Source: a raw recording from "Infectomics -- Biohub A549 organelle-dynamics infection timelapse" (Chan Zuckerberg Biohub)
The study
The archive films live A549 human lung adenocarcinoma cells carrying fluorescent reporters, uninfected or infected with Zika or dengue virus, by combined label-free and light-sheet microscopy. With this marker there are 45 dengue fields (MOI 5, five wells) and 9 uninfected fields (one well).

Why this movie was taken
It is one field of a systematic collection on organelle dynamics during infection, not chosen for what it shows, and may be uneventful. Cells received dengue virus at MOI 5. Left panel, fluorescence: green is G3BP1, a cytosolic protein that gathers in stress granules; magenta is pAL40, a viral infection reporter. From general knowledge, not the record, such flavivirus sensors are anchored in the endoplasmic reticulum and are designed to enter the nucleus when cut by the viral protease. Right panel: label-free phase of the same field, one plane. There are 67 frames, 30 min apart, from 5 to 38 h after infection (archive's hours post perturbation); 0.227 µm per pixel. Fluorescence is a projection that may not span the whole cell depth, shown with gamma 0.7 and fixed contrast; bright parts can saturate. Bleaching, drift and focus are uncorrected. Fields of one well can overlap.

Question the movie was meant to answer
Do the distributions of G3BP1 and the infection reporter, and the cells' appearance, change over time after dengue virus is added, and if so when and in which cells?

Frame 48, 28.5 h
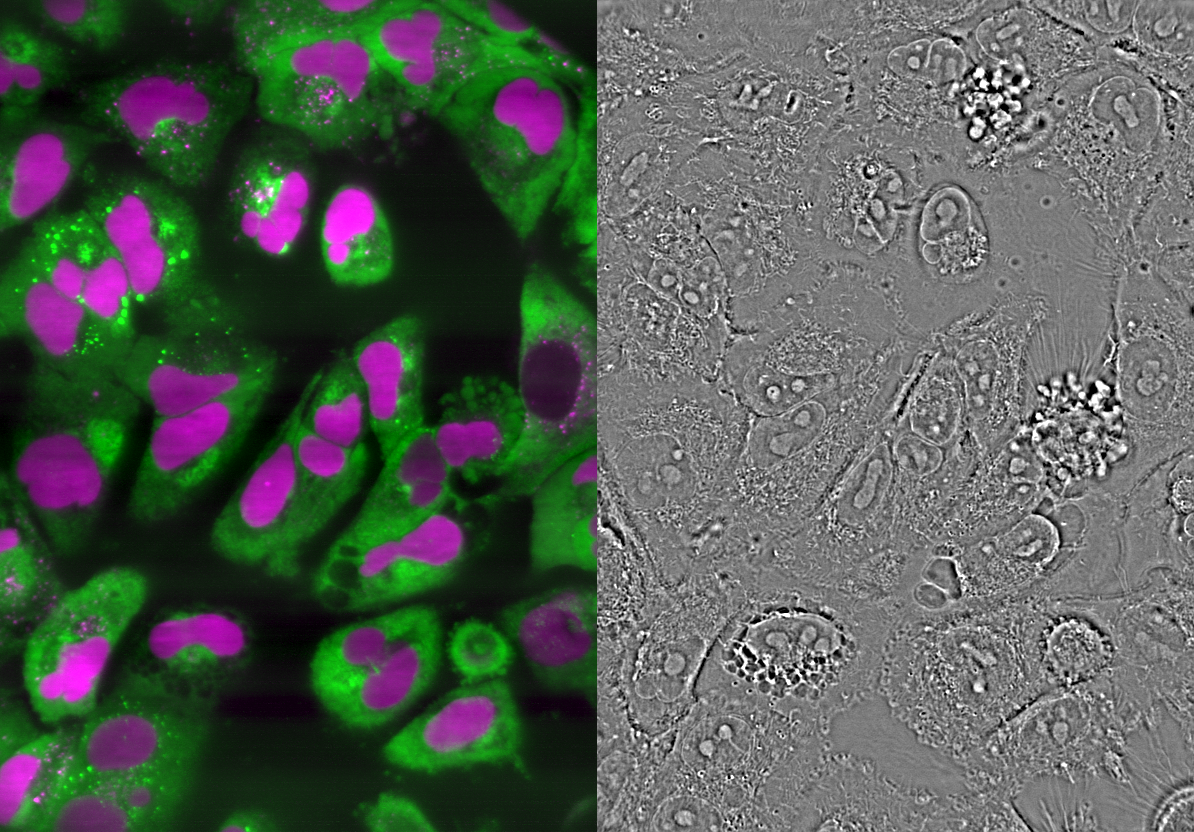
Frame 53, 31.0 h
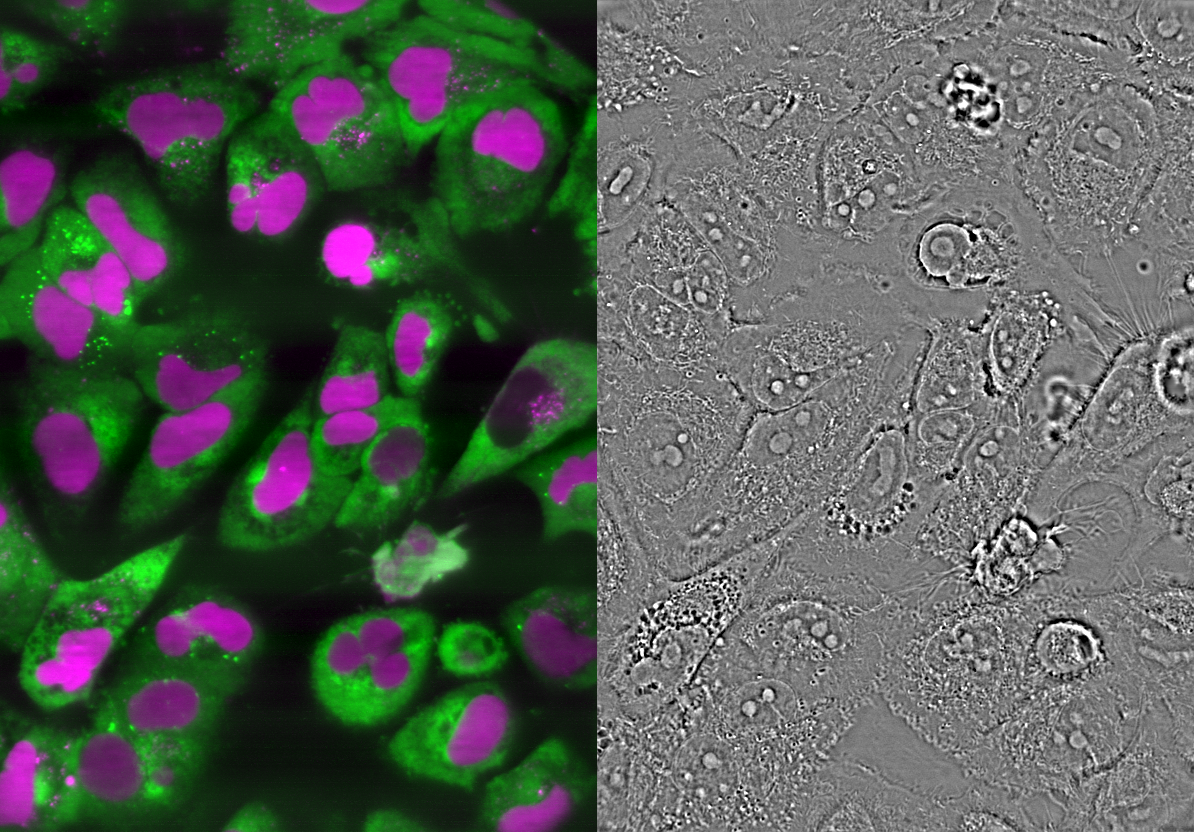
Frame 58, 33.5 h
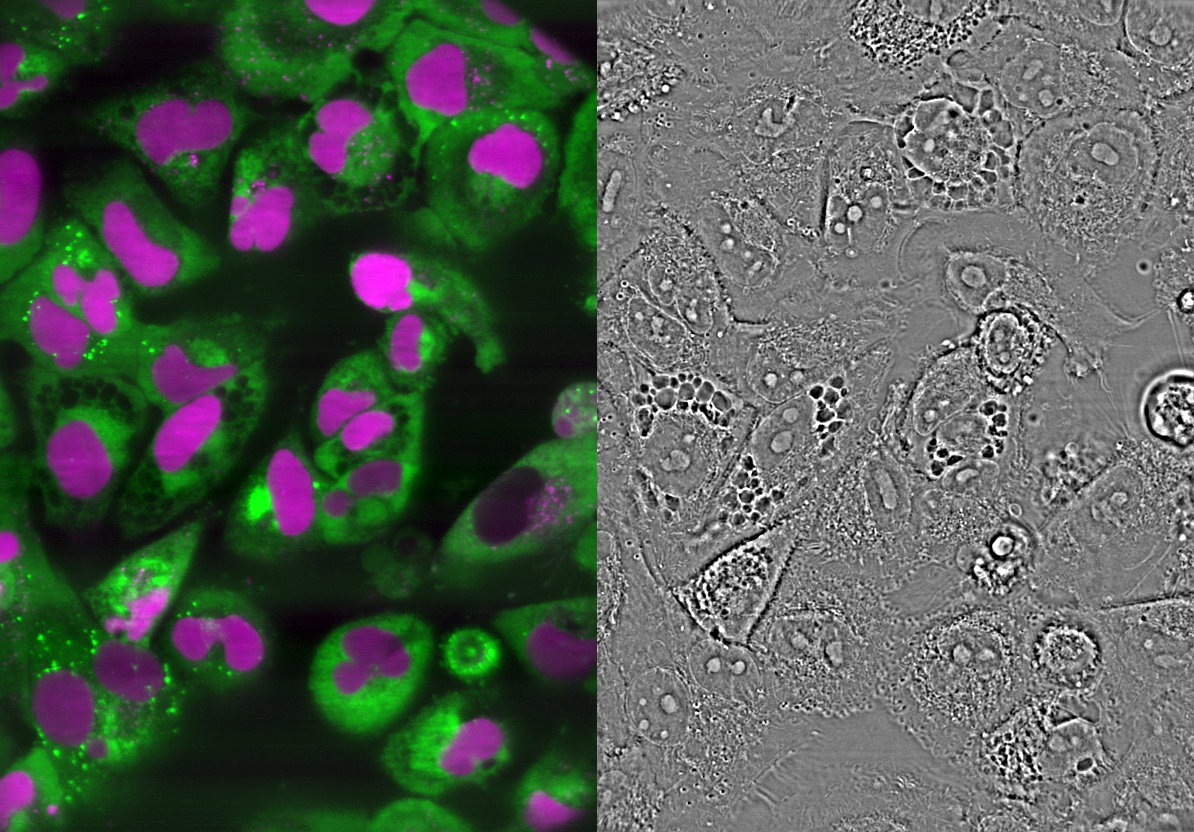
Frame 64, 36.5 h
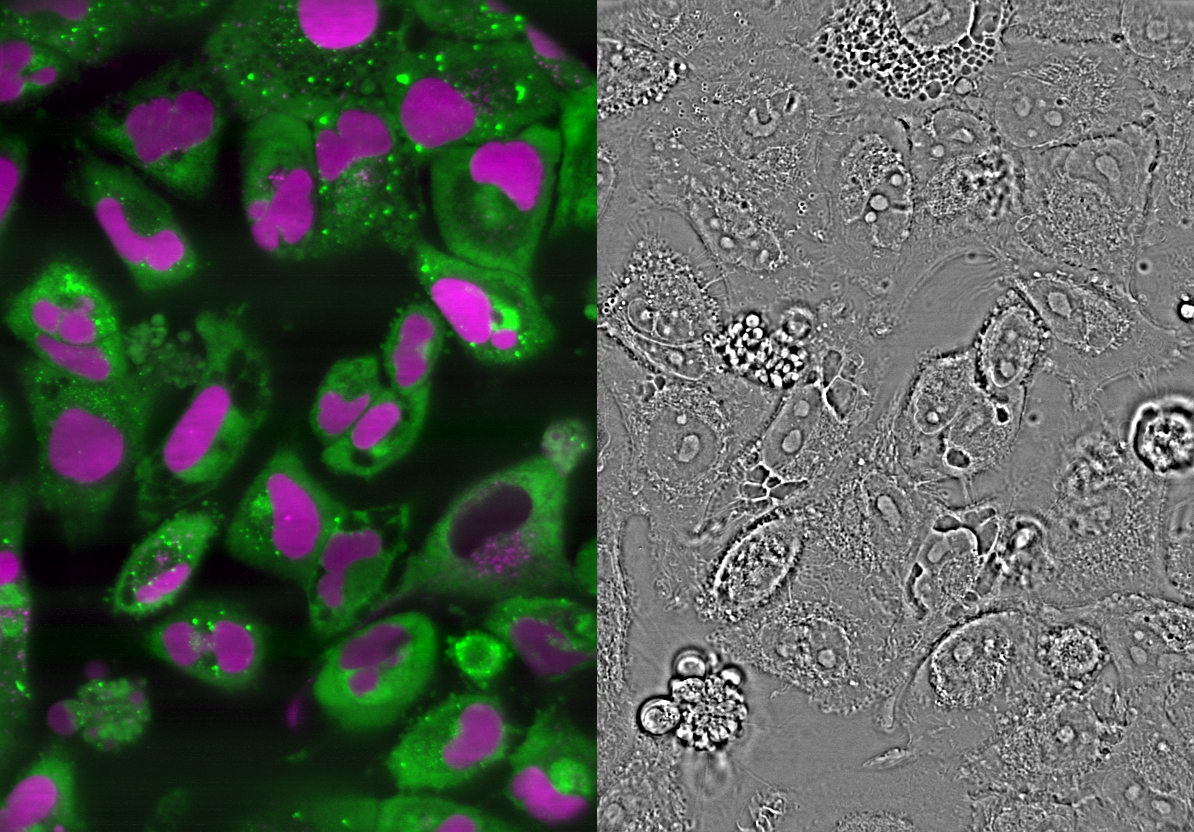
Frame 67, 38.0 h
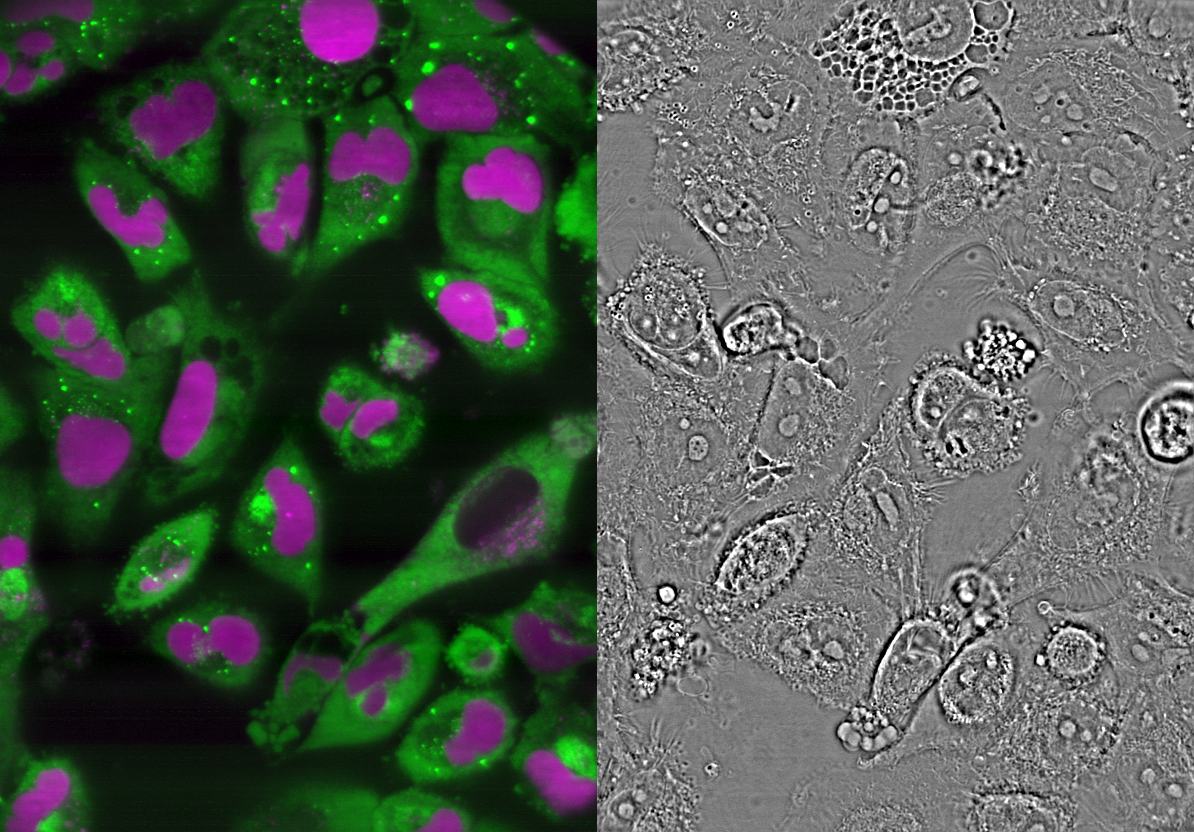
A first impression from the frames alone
Unequal division leaves a small round body without a pAL40-filled nucleus that keeps G3BP1 for over 10 h. The G3BP1-rich mitotic ball divides unequally by 27.5 h. One product spreads with a pAL40-filled nucleus; the other stays a small ball with a bright G3BP1 rim and dark centre to 38.0 h, and neither spreads nor visibly lyses. It may be an anucleate cytoplast, a cell with a large central vacuole, or a nucleated cell whose nucleus cannot retain the sensor. Its long retention of G3BP1 while neighbours bleb and lose reporter is striking. A cytoplast would test whether infection injury needs a nucleus.

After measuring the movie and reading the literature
Small sister of unequal division probably has a nucleus
A dengue-exposed cell divides unequally and its small round daughter survives to the end of filming, over 10 hours; it is not empty of infection reporter, because a small off-centre spot, probably its nucleus, is measurable in 13 of 21 frames.

The tests that would settle this, a DNA or lamin signal and the z-stack, are not available in these movies. What follows concerns one division.

The division stands. A cell with a large reporter-filled nucleus reaches metaphase at 26.0 h, and at 27.5 h there are two touching, blebbing products of clearly different size. Cleavage falls between frames, so sisterhood is a strong inference. The larger product spreads and its nucleus fills with reporter. The smaller stays a ball about 12-13 µm across in 21 of 21 later frames, to 38.0 h, keeping about three quarters of its early G3BP1 signal. Nothing as round and persistent was detected in 3 other dengue and 2 uninfected fields.

The absence of a reporter-filled nucleus does not stand. With the reporter viewed alone, the ball holds one compact spot, passing a fixed rule in 13 of 21 frames against 2-3% of random discs in uninfected cells. It was missed because it is dimmer than the sister's nucleus and lies under green. I read it as a small nucleus. Evidence against: no spot in 59-65, G3BP1 clearly lower there in only 4 of 13 frames, and no nuclear outline in phase. A thick ball with cytoplasm above and below could produce both weak exclusion and a spot that drops out.

The projection matters in both directions. It may not span full depth, so absence in some frames is not absence of a nucleus; the gap could be produced by it. The ball's cross-section is smaller in no-spot frames, but exceptions and serial dependence make that weak. Projection is unlikely to have created the spot, although an overlying or underlying reporter-filled fragment cannot be excluded.

G3BP1 foci appear at about 32.5-36.5 h and are gone by 37-38 h. This suggests living cytoplasm; whether they are stress granules is untested. A void at one edge in 29.5-31.5 h looks like a transient vacuole.

Why the division was unequal and why the ball never spreads are untested. A dark patch beside the plate may be stray chromatin. A link to dengue cannot be made from one event.

A better cytoplast candidate, also n=1, is in well A2: a cell without visible reporter divides at about 11 h; one product keeps several nuclear lobes, the other spreads without a clear nuclear void until about 25 h. Its infection state is unknown.

Moderately unequal division in culture is known (PMC4274116), as is this reporter principle (PMC9640912). What remains is one described case.

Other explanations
1. Anucleate cytoplast: about 6%. For: small, dim in the merge, no spot in 59-65, no nuclear outline in phase. Against: spot in 13 of 21 frames. Comparator: the A2 product has red maximum at most 0.017 in 8 of 8 frames against 0.11-0.19 here when visible; weak, because that lineage lacks visible reporter.
2. Reporter-filled ER or autophagic lump, not a nucleus: about 8%. For: G3BP1 not excluded in most frames. Against: smooth and single, low G3BP1 in 4 frames, strong contrast at the end.
3. Nucleated, but the nucleus really loses and regains reporter in 59-66: about 6%; this is a variant of the nucleated reading. For: overlaps the G3BP1 foci; the sister has no such gap. Against: cytosolic red falls too instead of rising. A neighbour's nucleus also dips at frame 63 (0.117, from about 0.15-0.16 before and 0.153 after), so some field-wide depth or focus change occurred, though too small to explain the whole gap.
4. Debris or a detached neighbour rather than a sister: about 5%; a 30 min gap hides the furrow. Against: both bodies touch on one axis and share mitotic-looking mixed cytoplasm at frame 46.
5. Vacuole as the dark centre: real void in 50-54, but transient, peripheral and apart from the reporter spot.
6. Bleed-through or display artefact producing the spot: under 2%; green does not track it.

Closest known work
PMC4274116 (opened, passages) is nearest: mass partitioning at cytokinesis; it cites earlier work with 8-10% average asymmetry, and disturbing the cytoskeleton raises asymmetry. Same kind of event; no virus, no A549 in the passages read. Left as new: one individual case in a dengue-exposed A549 cell with its daughter followed for 10 h, which is description, not a principle.
PMC9640912 (opened, passages): ER-anchored, protease-released nuclear reporter in living dengue-infected U2OS cells. Same sensor principle; passages read do not treat unequal divisions.
PMC9066052 (abstract only): misaligned chromosomes ensheathed by endomembranes delay mitosis and missegregate; a lead for the dark patch in frame 44.
PMC8885824 (abstract only): smaller daughter of an unequal worm neuroblast division dies; analogy.
PMC7500557 (abstract only): cytoplasts made by enucleation; bears only on the disfavoured cytoplast reading.

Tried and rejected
Whole-field loss of red as the full cause of the gap: rejected, since the sister fades smoothly, though one neighbour dips at frame 63. Three-way division: unlikely. Automatic telophase-pair ratios picked mostly unrelated neighbours and debris; not used. Mitotic volume by threshold was unstable; no volume ratio claimed. Small-window granularity was dominated by the ball's edge and showed no rise in 56-64; the foci rest on images and on the 99.5th percentile/median ratio (1.7 early, 2.9 at frame 60, 1.75 at 67). Spot areas printed for frames 59-65 in a check are noise. A check's claim of frequent G3BP1 exclusion was narrowed after a check.

